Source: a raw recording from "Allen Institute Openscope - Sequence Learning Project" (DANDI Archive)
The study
Head-fixed mice on a running wheel passively watch three 2 s greyscale natural movie clips (A, B, C) while a multi-plane two-photon microscope images four visual cortical areas at two depths each. Random-order sessions come before and after training on the fixed sequence A-B-C. The authors ask whether cortical neurons come to predict a learned sequence, and whether this is common to several areas.

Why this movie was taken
It is one excerpt of many, not chosen for its content, and may be uneventful. It shows primary visual cortex, 275 µm deep, in an awake female (mouse 686385, 168 days, Cux2-CreERT2;Camk2a-tTA;Ai93), 3 min into a random-order session after four training sessions. GCaMP6f in upper-layer excitatory neurons brightens when a cell fires. Left: fluorescence. Right: dF/F against each pixel's median in the clip, 0% black to +33% white; flickering speckle is noise. Clips or grey screen change every 2 s from 0.9 s; grey starts at 14.9, 22.9, 28.9, 32.9, 42.9, 56.9 and 58.9 s. Recorded running speed is 0 throughout. 161 frames over 59.58 s (about 0.37 s apart), each averaging 4 raw frames; 1.2 µm pixels. Motion-corrected, cropped, shrunk and smoothed, so brief or weak signals may be blurred; bleaching is uncorrected.

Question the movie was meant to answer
Which cells, if any, change in brightness, when, and is there any relation to the clips or grey screen?

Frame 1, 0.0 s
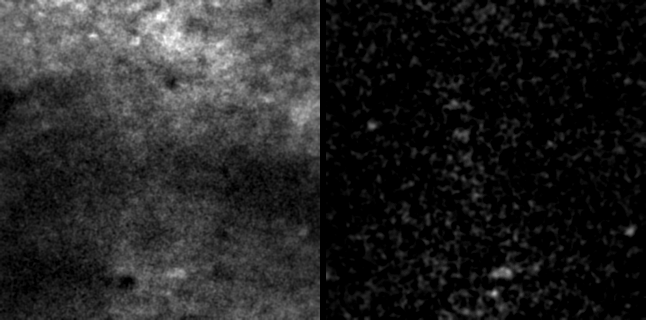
This is a patch of primary visual cortex in which upper-layer excitatory neurons, mainly pyramidal cells, carry GCaMP6f. Visual drive reaches them from thalamus largely through layer 4, and is shaped by neighbouring cells, inhibitory neurons and feedback from higher areas. When a neuron fires, calcium enters through voltage-gated channels and the indicator brightens within tens to hundreds of milliseconds, then fades over several hundred more. In other work these cells fire sparsely, each preferring particular image features, so a clip should recruit only a few. The mouse has been trained on A-B-C, but the order is now random, so the test is whether cells follow the clip itself or the learned expectation.

At this moment most of the population is quiet. A few compact sites exceed their own median: the clearest is an elongated patch, perhaps more than one cell, beside a dark hole that is probably a vessel, with a smaller one just below it and others near both flanks. Fainter patches in the centre of the field may be weakly active somata or neuropil, but barely clear the noise. The broad bright and dark zones in raw fluorescence probably reflect uneven expression and shadows of overlying vessels, rather than activity. One frame cannot link these sites to a stimulus.

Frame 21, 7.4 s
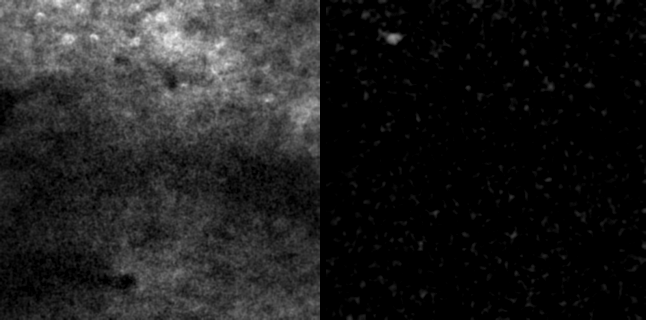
Different neurons fire in turn while the clips run without a grey screen, and two of them fire at the same moment of a repeated clip. The vessel-side patch, an upper-field cell and a cell near the upper right flank are already bright at 0.7 s, before the 0.9 s change, so this group belongs to the end of clip A. The patch has faded by about 2 s. The flank cell dips at 1.1 s, then saturates the dF/F scale from 1.5 to 2.2 s in clip C and decays. It saturates again at 5.6 s, 0.7 s into the next C, and a right-central cell also fires at 1.5 and 5.6 s. This fits drive by a feature about 0.6 s into C, although the flank cell's bout at 0.7 s in A shows it is not exclusive.

A further upper-central cell fires from 4.8 to 5.6 s, across the change, so its driving clip is ambiguous. A central cell saturates at 1.5 s and returns weakly at 4.8 s. At 7.4 s, 0.5 s into clip B, a single cell stands out near the upper left while the surrounding field sits about 2% below its median, probably a shared drop in neuropil activity.

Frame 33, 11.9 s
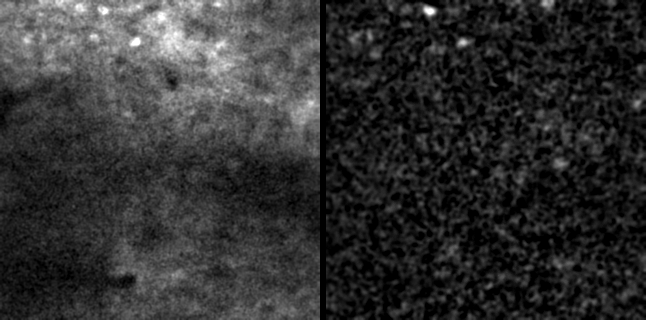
Firing passes from one sparse group of neurons to another as the clips continue. The upper-left cell brightens from 7.4 to 8.2 s, through the middle of clip B, and has nearly faded by 8.9 s. At 9.3–9.7 s a compact site about one cell-width below it lights up, more likely a neighbour than the same cell.

An upper-field neuron begins to brighten at 9.3 s, 0.4 s into clip C, and saturates the dF/F scale from 9.7 to 10.4 s. It dims by 11.2 s, so it probably fired a sustained bout rather than one brief burst, followed by calcium clearance. A weak signal persists at 11.9 s, so a few more spikes are possible. A cell near the upper right flank also brightens at 9.7 s, as it did weakly at 5.6 s, both 0.7–0.8 s into C. At 11.9 s, 1 s into clip B, another cell near the upper edge is bright.

The surrounding field rises at 8.9 and 11.9 s and is lowest, 3.6% below its median, at 10.8 s. Lateral shifts are too small to explain this, so shared neuropil or brain-state fluctuation is more likely. Two matching responses suggest clip preference but cannot yet exclude chance.

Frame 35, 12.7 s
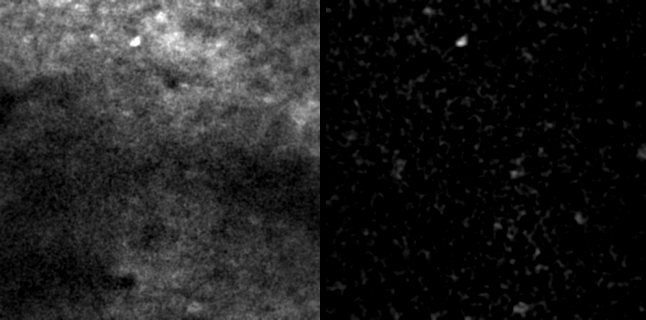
The upper-field neuron that burst at 9.7 s fires again. Its remaining weak signal at 11.9 s climbs to saturation at 12.3 s and is still strong at 12.7 s, so renewed spiking, not just slow calcium clearance, must be adding to it. The rise comes about 1.4 s into clip B, against 0.8 s or less into the previous clip, C. The cell may prefer a feature shared by different moments of the clips, or be bursting spontaneously.

The upper-edge cell has faded by 12.3 s, when two mid-field sites and a diffuse left-central patch brighten modestly. One mid-field site and the patch persist weakly at 12.7 s, making brief real activity more likely than noise.

The surrounding field falls from 3.4% above its median at 11.9 s to 1.4% below it at 12.7 s, before the next clip change. The tissue shows no matching shift, so a drop in shared neuropil activity is the likelier cause. The active cell's wedge shape may include a neighbouring process. Weak firing is harder to see against such a drop, so faint decreases here are not evidence that individual cells stopped.

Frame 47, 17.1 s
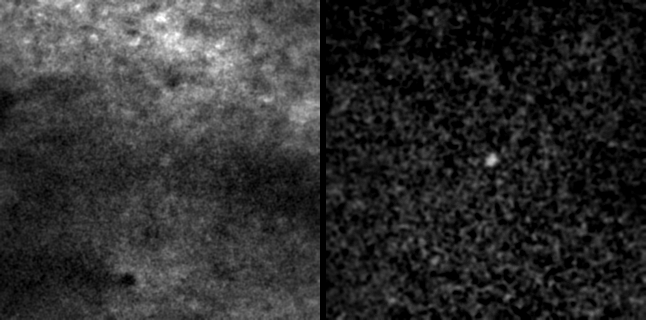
The population fires sparsely through the last clip, then goes silent when the screen turns grey. The earlier upper-field burst has faded by 13.4 s. A cell in the lower right, already weakly active before the 12.9 s change, brightens at 13.8 s, dims to about half at 14.2 s and peaks at 14.5 s, so it fires at least two bouts, both within the clip. Two other cells, central and upper-central, light up only around 14.2 s. An upper-edge cell flashes at 13.8 s and is brightest at 14.9 s; as that frame sits on the grey onset, late-clip drive and an offset response cannot be separated for this one.

From 15.6 to 16.4 s no cell stands out and the field falls to 3.4% below its median. The fall builds over about a second and begins to reverse before grey ends, so it looks like lost visual drive and calcium clearance rather than a step in screen light. At 17.1 s, as clip C begins, one central cell fires and the field rises to nearly 3% above its median, probably from renewed neuropil input. This is the first hint of a grey-screen effect; smaller dips also occurred during clips, so it needs repeating.

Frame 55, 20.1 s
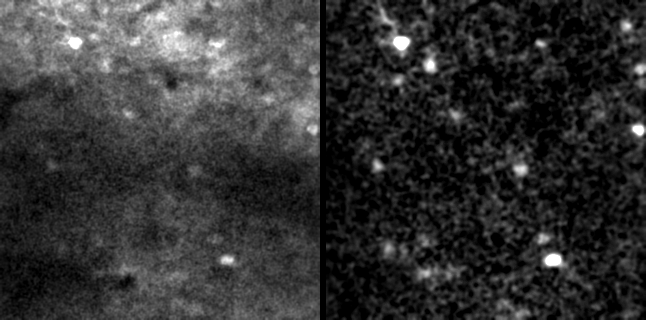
With two clips running back to back, firing passes between single neurons and then spreads to the most widespread activity so far. The central cell dims by 17.5 s, when the neuron near the upper right flank fires 0.6 s into clip C, matching its earlier activity at 5.6 and 9.7 s in C. At 18.6 s an upper-central neuron peaks, and a cell about 50 µm away, already faint, peaks at 19.0 s as the first dims. The first brightens again by 20.1 s, so it refires. As C ends, at 19.0 s, two upper-left cells and an upper-edge cell brighten; the upper-left pair also fired as C ended at about 3 and 7 s, so they probably follow a late feature of C.

Another upper-left neuron and a lower-right one, modestly active by 19.7 s, saturate the dF/F scale at 20.1 s alongside a flank cell; about 17 sites are active, against a typical 3. A thin process beyond the upper-left soma lights up too, probably its dendrite loaded with calcium by back-propagating spikes. Arriving 1.2 s into clip B, this fits shared drive from a mid-clip feature, though a spontaneous population event is possible.

The field only sags to its median around 19.0 s before rising 4%, far less than the fall on grey.

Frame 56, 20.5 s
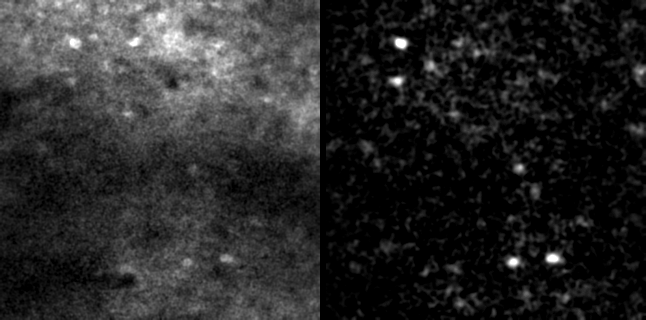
The widespread activity starts to break up as roughly half of the recruited neurons fall below detection, others dim and a few new ones fire. Active sites drop from about 17 to 13 in 0.4 s. A new cell, some 45 µm from the lower-right neuron, goes from undetectable to near the top of the dF/F scale, so it has probably just fired several spikes. A site below the upper-left neuron, already active at 20.1 s, brightens further. The upper-left and lower-right neurons remain bright but shrink in area, which fits decaying calcium after a burst, with or without a few extra spikes.

The flank cell drops from saturation to a trace, and the upper-left cell's process disappears. Thin dendrites generally clear calcium faster than somata, but the whole field also falls, from 4% to 1% above its median, and could hide such a weak signal.

At 1.6 s into clip B, with no screen change, this turnover fits neurons tuned to successive moments of the clip, though staggered recruitment in a spontaneous event would look the same.

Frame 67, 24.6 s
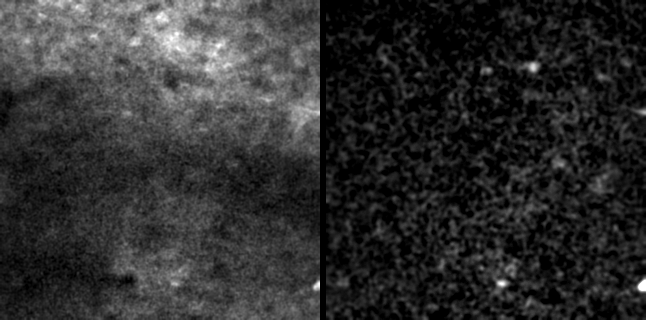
The population again falls nearly silent around a grey onset, but this time neurons resume firing while the screen is still grey. An upper-edge neuron saturates at 20.9 s, at the change between two showings of clip B and so too early to be driven by the new one. An upper-central and a right-flank neuron fire at 21.6 s as the field rises, and a neuron near the lower right corner takes over at 22.0 s. Firing is already sparse by 22.7 s, before grey begins at 22.9 s, but the field is still above its median then and falls to 1.8% below it by 23.5 s. That fall supports reduced drive on grey better than the quiet cells do.

A neuron cut by the right border, probably a neighbour of the corner cell, appears at 23.8 s, 0.9 s into grey, and saturates by 24.2 s together with a lower-central cell. An upper-central cell joins at 24.6 s, when the field has recovered to nearly 3% above its median. With clip A due only at 24.9 s, recurrent spontaneous input or a late response to the grey could drive them. Expectation of the next clip is possible, but untested here.

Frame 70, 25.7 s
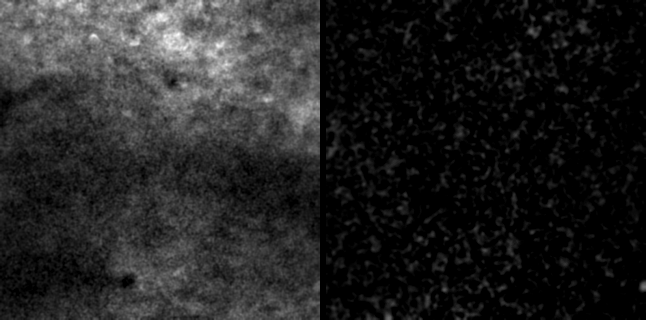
The population falls quiet as a new clip begins, the reverse of what a simple visual-onset response would give. The border neuron is still saturated at 24.9 s, right at the grey-to-clip change, then roughly halves with each frame to a weak trace by 25.7 s. That pace, a fall to about a quarter in 0.8 s, fits GCaMP6f decay after a burst that ended around the change, with little or no further firing. The upper-central and lower-central cells are already fading at 24.9 s, so their bouts began and probably ended before the clip could act on them. A diffuse patch toward the right flank, probably neuropil or an out-of-focus cell, strengthens at 24.9 s and is gone by 25.3 s.

The field falls from 3.6% above its median to about its median by 25.3 s and stays there, so the late-grey rise has ended rather than a new dip begun. At the previous return from grey it rose further, but that clip was C and this one is A, so the two may simply drive this patch differently; a shared fluctuation unrelated to the screen is the other explanation.

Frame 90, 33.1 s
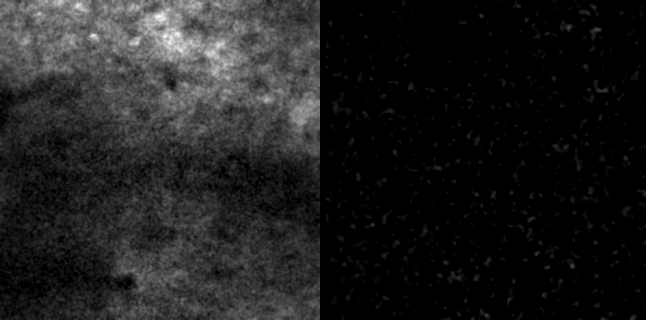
Firing again passes between small groups of neurons, and this time some are clearly active on grey. At 26.8 s, just before the clip change, one cell near the upper right flank saturates the dF/F scale, three upper-left cells and some lower ones brighten more modestly, and the field rises. The flank cell stays strong into the next clip, to 27.6 s. By 28.3 s, 1.4 s into that clip, these are quiet and different cells saturate at the upper edge, upper right and lower right, fitting tuning to particular moments or spontaneous turnover.

At 29.4 s, 0.5 s into grey, a lower-central cell saturates with a weaker cell well above it. The border neuron that fired through the previous grey fires again at 30.2 s, also on grey, so it may respond to the grey itself or to clip offset after a delay. An upper-central cell is bright from 30.2 s on grey, decays, and refires at 31.7 s in clip B.

No cell stands out at 33.1 s, but the field had already fallen to 3.3% below its median at 32.8 s, before grey began, so this fourth grey onset cannot count as evidence for a screen effect, unlike the first three.

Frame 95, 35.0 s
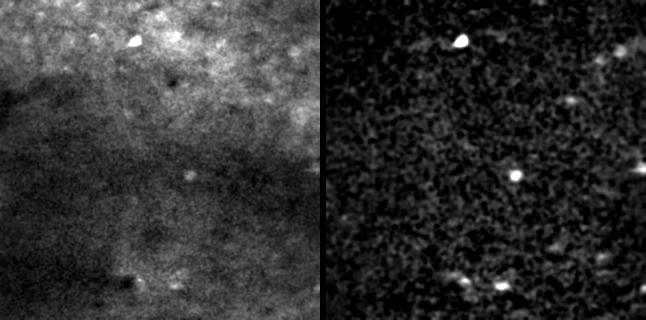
Neurons fire during the grey screen, so it does not silence the population, and a broader group joins as the next clip begins. About 0.6 s into grey the border neuron near the lower right corner saturates the dF/F scale, stays bright to 34.3 s, then fades, which suggests sustained spiking followed by calcium clearance. This is its third bout, and all three came during grey screens, so it may signal clip offset after a delay, or the grey itself; three bouts remain too few to exclude chance. A lower-central neuron climbs more slowly, peaks at 34.3 s and fades as a neighbour about 20 µm away brightens.

At 35.0 s, around the 34.9 s change, an upper-field neuron, a central one and that neighbour are strongly bright, with weaker sites elsewhere. All three were already faintly active at 34.6 s, so their firing began before the clip; its onset may have boosted them or recruited others. The field also rises gradually through grey, which favours recurrent activity or brain state over clip drive or a step in screen light. Anticipation is conceivable but cannot be tested here.

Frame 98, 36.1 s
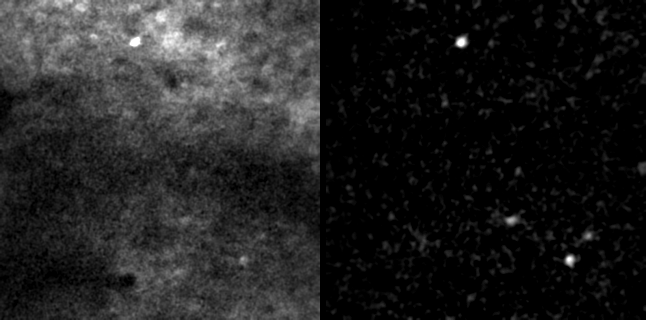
Firing passes from the group active at the grey-to-clip change to a second broad group about 0.8 s into clip B, while one upper-field neuron stays active throughout. The central neuron drops from saturation to about half by 35.4 s, as expected of calcium clearance after a brief burst that the clip did not sustain. The lower-central site also fades, and the cell just above it, which fired on grey, is bright again at 35.4 s.

At 35.7 s about 15 sites are active, led by a lower-right neuron with a weaker neighbour and an upper-right cell. The lower-right and upper-right cells were also active at 31.7–32.0 s, likewise 0.8–1.1 s into clip B, which favours tuning to that moment of the clip; in a training session four days earlier the same lower-right site fired about 1 s into four showings of B. At 36.1 s only a few remain, with another cell appearing between them and the centre. The upper-field neuron's plateau of over 1 s suggests repeated spiking, but because it began on grey, clip drive alone cannot explain it.

The field falls sharply at 36.1 s, mid-clip, so such dips do not require a screen change.

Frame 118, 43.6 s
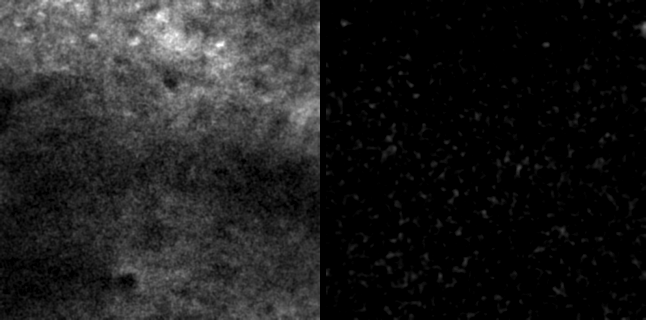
The population falls almost silent soon after grey onset, following a run of clips that recruited changing groups of neurons. The upper-field neuron keeps firing in bouts: it dims by 38.0 s, saturates again at 38.4 s, is quiet at 41.0 s and saturates again at 42.5 s. These two rises come 1.5–1.6 s into clip B, like the one at 12.3 s, so a late feature of B may drive it on top of a persistent excitability.

Other neurons turn over around it. A lower-left neuron saturates at 38.0–38.4 s. At 39.8 s, 0.9 s into clip C, an upper-edge and a right-flank neuron saturate; both fired at 5.6 s, at about the same point of C. The flank neuron is still bright at 41.0 s, when the upper-left pair that marks the end of C appears, as it did near 3, 7 and 19 s, along with a cell beside the lower dark hole that refires more strongly by 42.5 s.

At 43.6 s, 0.7 s into grey, these bouts have cleared, leaving mainly a cell cut by the upper right border. The field was near its median before the screen changed and is 3% below it by 43.2 s, which strengthens the case for reduced visual drive.

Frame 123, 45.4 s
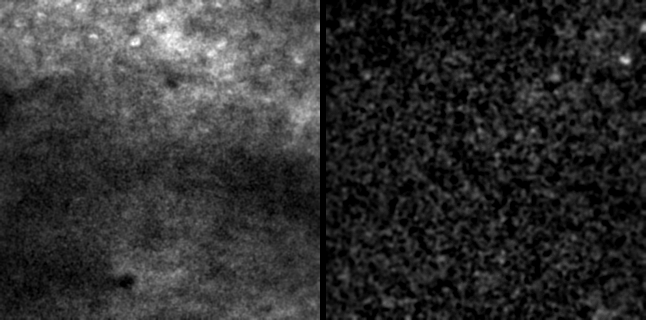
One neuron, cut by the upper right border, fires through the grey screen while almost all others stay quiet. It dims at 44.3 s, saturates the dF/F scale at 44.7 s, before the clip starts at 44.9 s, and fades by 45.4 s. This fits two bouts of spikes with calcium clearance between, probably spontaneous or a late offset response; it also fired once in clip B at 7.8 s, so it is not tied to grey.

The surrounding field stays low at 43.9 s, begins to recover by 44.3 s and is clearly higher by 44.7 s, still on grey. The new clip therefore cannot have started this recovery. A late-grey rise was also seen around 24.6 and 34.6 s, which suggests returning recurrent or neuropil activity; anticipation remains possible.

At 45.4 s, 0.5 s into clip C, the neuron near the upper right flank brightens. It did the same 0.5–0.8 s into C around 5.6, 9.7, 17.5 and 39.5 s, and was quiet at that point of every A, B and grey presentation so far, so it very probably responds to a feature of this clip. Broad recruitment of other cells at clip onset is absent.

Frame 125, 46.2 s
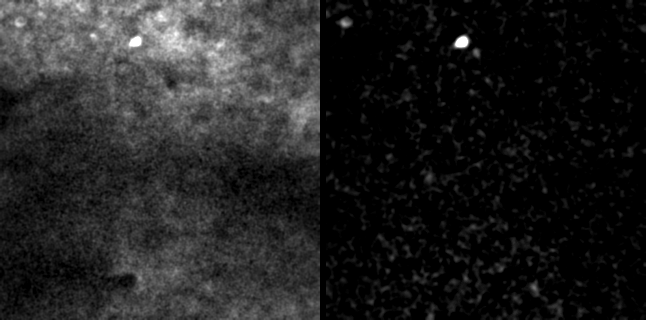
A single upper-field neuron starts firing strongly about 0.9 s into clip C. It shows no dF/F signal at 45.4 s, saturates the scale by 45.8 s and is still saturated at 46.2 s, standing out even in raw fluorescence. That step fits a burst, and the saturation at 46.2 s could be continued spiking or calcium not yet cleared. This is the same site that burst at 9.7 s, at a similar delay into C. It was silent at this point of three other showings of C, and its rises at 12.3, 38.4 and 42.5 s came 1.4–1.6 s into clip B, so it may prefer features in both clips but responds unreliably.

The upper-right-flank neuron falls nearly quiet by 45.8 s, so its response was brief. A lower-right cell flashes at 45.8 s and leaves only a trace, while an upper-left cell stays modestly active in both frames.

The field falls sharply by 46.2 s, mid-clip and across both the upper and lower halves, without a measurable shift of the tissue. A drop in shared neuropil activity is therefore the simplest reading.

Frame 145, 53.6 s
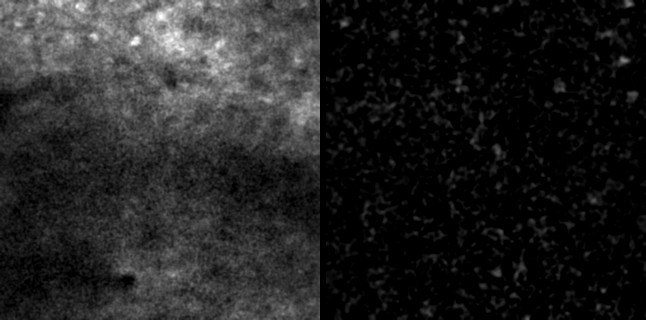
Sparse firing continues through an unbroken run of clips, and it again follows clip C. As C ends at 46.9 s, the upper-left pair fires once more. The upper-field neuron dims by 47.3 s, refires strongly at 48.4 s, 1.5 s into clip B, stays bright to 49.2 s and is faint at 49.9 s; a weaker bout follows at 52.1 s. An upper-edge neuron saturates at 47.3 s, and a second upper-edge cell and the upper right border cell at 47.7 s.

The upper-right-flank neuron climbs from 51.4 s to saturation at 51.8 s, 0.9 s into C, and fades by 52.5 s. It brightens again, more weakly, at 53.6 s, 0.7 s into the next C, so it has followed this clip in seven of eight presentations. A separate neuron about 45 µm below it saturates at 52.1 s and fades by 53.6 s, and a central cell flashes with it. By 53.6 s few other cells are active.

The field is low at 49.9 s, mid-clip in A, and at 52.5 s, but high at 51.0 s, only 0.1 s after a change and probably too early for clip drive. Shared neuropil activity or brain state fits these swings better than the screen does.

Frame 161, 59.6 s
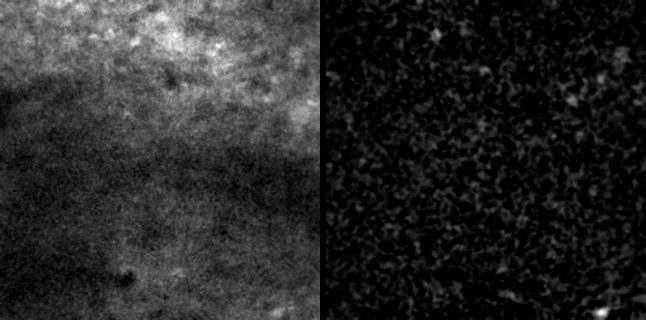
Neurons keep firing in brief, sparse bouts, then fall silent on grey and resume within it. At 54.0 s, 1.1 s into clip C, an upper-left, an upper-right and a right-central cell are strongly bright. The upper-left pair fires again at 54.7–55.1 s as C ends, and at 55.5 s the population is nearly silent 0.6 s into clip B. At 56.6 s, 1.7 s into B, the upper-field neuron saturates the dF/F scale again, with weaker cells at the upper edge, right of centre and near the bottom. All are quiet by 57.7 s, consistent with short bursts and calcium clearance.

The field falls from 2% above to nearly 3% below its median after this sixth grey onset, though it also fell by 2% at 55.5 s, so grey is not the only cause. It recovers by 58.5 s, still on grey, with one right-flank cell active. A neuron at the lower edge peaks at 59.2 s, 2.3 s into grey, and is fading at 59.6 s, with several upper cells weakly active; this is late for a simple offset response and probably spontaneous.

Across this excerpt a few cells do follow clip C, and grey onsets lower population activity, but many bouts have no reliable tie to the screen.

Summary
In this patch of visual cortex, upper-layer excitatory neurons combine visual, local and feedback input, and their spikes let in calcium that brightens GCaMP6f. Most cells stayed quiet while small, changing groups fired brief bouts, in line with the sparse responses known from awake mouse visual cortex, where a natural image drives about 1.5% of cells [PMC7018721]. A few cells kept a fixed appointment with clip C: one near the upper right flank fired 0.5–0.9 s into it, and an upper-left pair fired as it ended. An upper-field neuron fired long, repeated bouts (9.7–13 s, 35–40 s, 42.5, 45.8, 48.4 and 56.6 s), often late in clip B. The broadest recruitment, about 17 sites at 20.1 s, broke up over about 1 s; another broad group followed the grey-to-clip change at 35.0–35.7 s. Activity fell soon after most grey onsets and recovered before grey ended, and a border neuron fired on grey at 24.2, 30.2 and 33.5–34.3 s. The surrounding signal also rose and fell during clips, probably through shared neuropil activity or brain state. The mouse did not run, so locomotion cannot explain these changes.

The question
Individual neurons clearly change, and some changes are related to the screen. The upper-right-flank neuron brightened in seven of eight showings of C (about 5.6, 9.7, 17.5, 39.5, 45.4, 51.8 and, weakly, 53.6 s) and at that phase in none of the other 21 presentations. The upper-left pair did so at the end of C (about 3, 7, 19, 41, 47 and 55 s, weakly at other times). These survive correction for testing all sites, and across the population responses depend on which clip is shown. In the second after grey onset the field averaged 1.7% below its median, against 0.8% above it in clips, with about 1 active site against 4. One of the six onsets (32.9 s) was preceded by a dip, and clips also contain quiet frames (25.7, 55.5 s), so grey is not the only cause. Most other bouts, including those at 20.1 s and the lower-edge cell at 59.2 s, cannot be assigned. Clips were in random order and no pre-training recording is shown, so the movie cannot test learned expectation.

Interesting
1. Activity returns during grey. The field recovers before the next clip around 24.6, 34.6 and 44.7 s, and at 58.5 s within longer grey, while one border neuron fired in three of six grey screens and began no bout in a clip. This could be a delayed offset response, recurrent rebound, changing arousal or, less likely, anticipation. Confidence in the dip and recovery is moderate; in the border neuron's preference, low. The gradual time course argues against screen light, and no lateral shift accompanies it. Varying grey duration unpredictably while tracking pupil size and a calcium-independent reference signal would test this.

2. One upper-field neuron seems unusually persistent, with bouts spanning several clips and a plateau begun on grey (35.0–36.1 s). Six of its fresh rises come 1.3–1.7 s into clip B, out of eleven showings, but others come in C or on grey. It may combine high excitability with a preferred late feature of B. Recurrence is fairly certain; the preference is only suggestive. Many repeats per clip and long grey periods would separate these.

3. The upper-left pair marks the end of C whichever clip follows. Because its rise can start before the change, a late visual feature of C is the simplest cause, but a response to the transition out of C is possible. Confidence in the timing is high, in the cause low. Following C with grey, or freezing its last frames, would tell these apart; neither happens here.

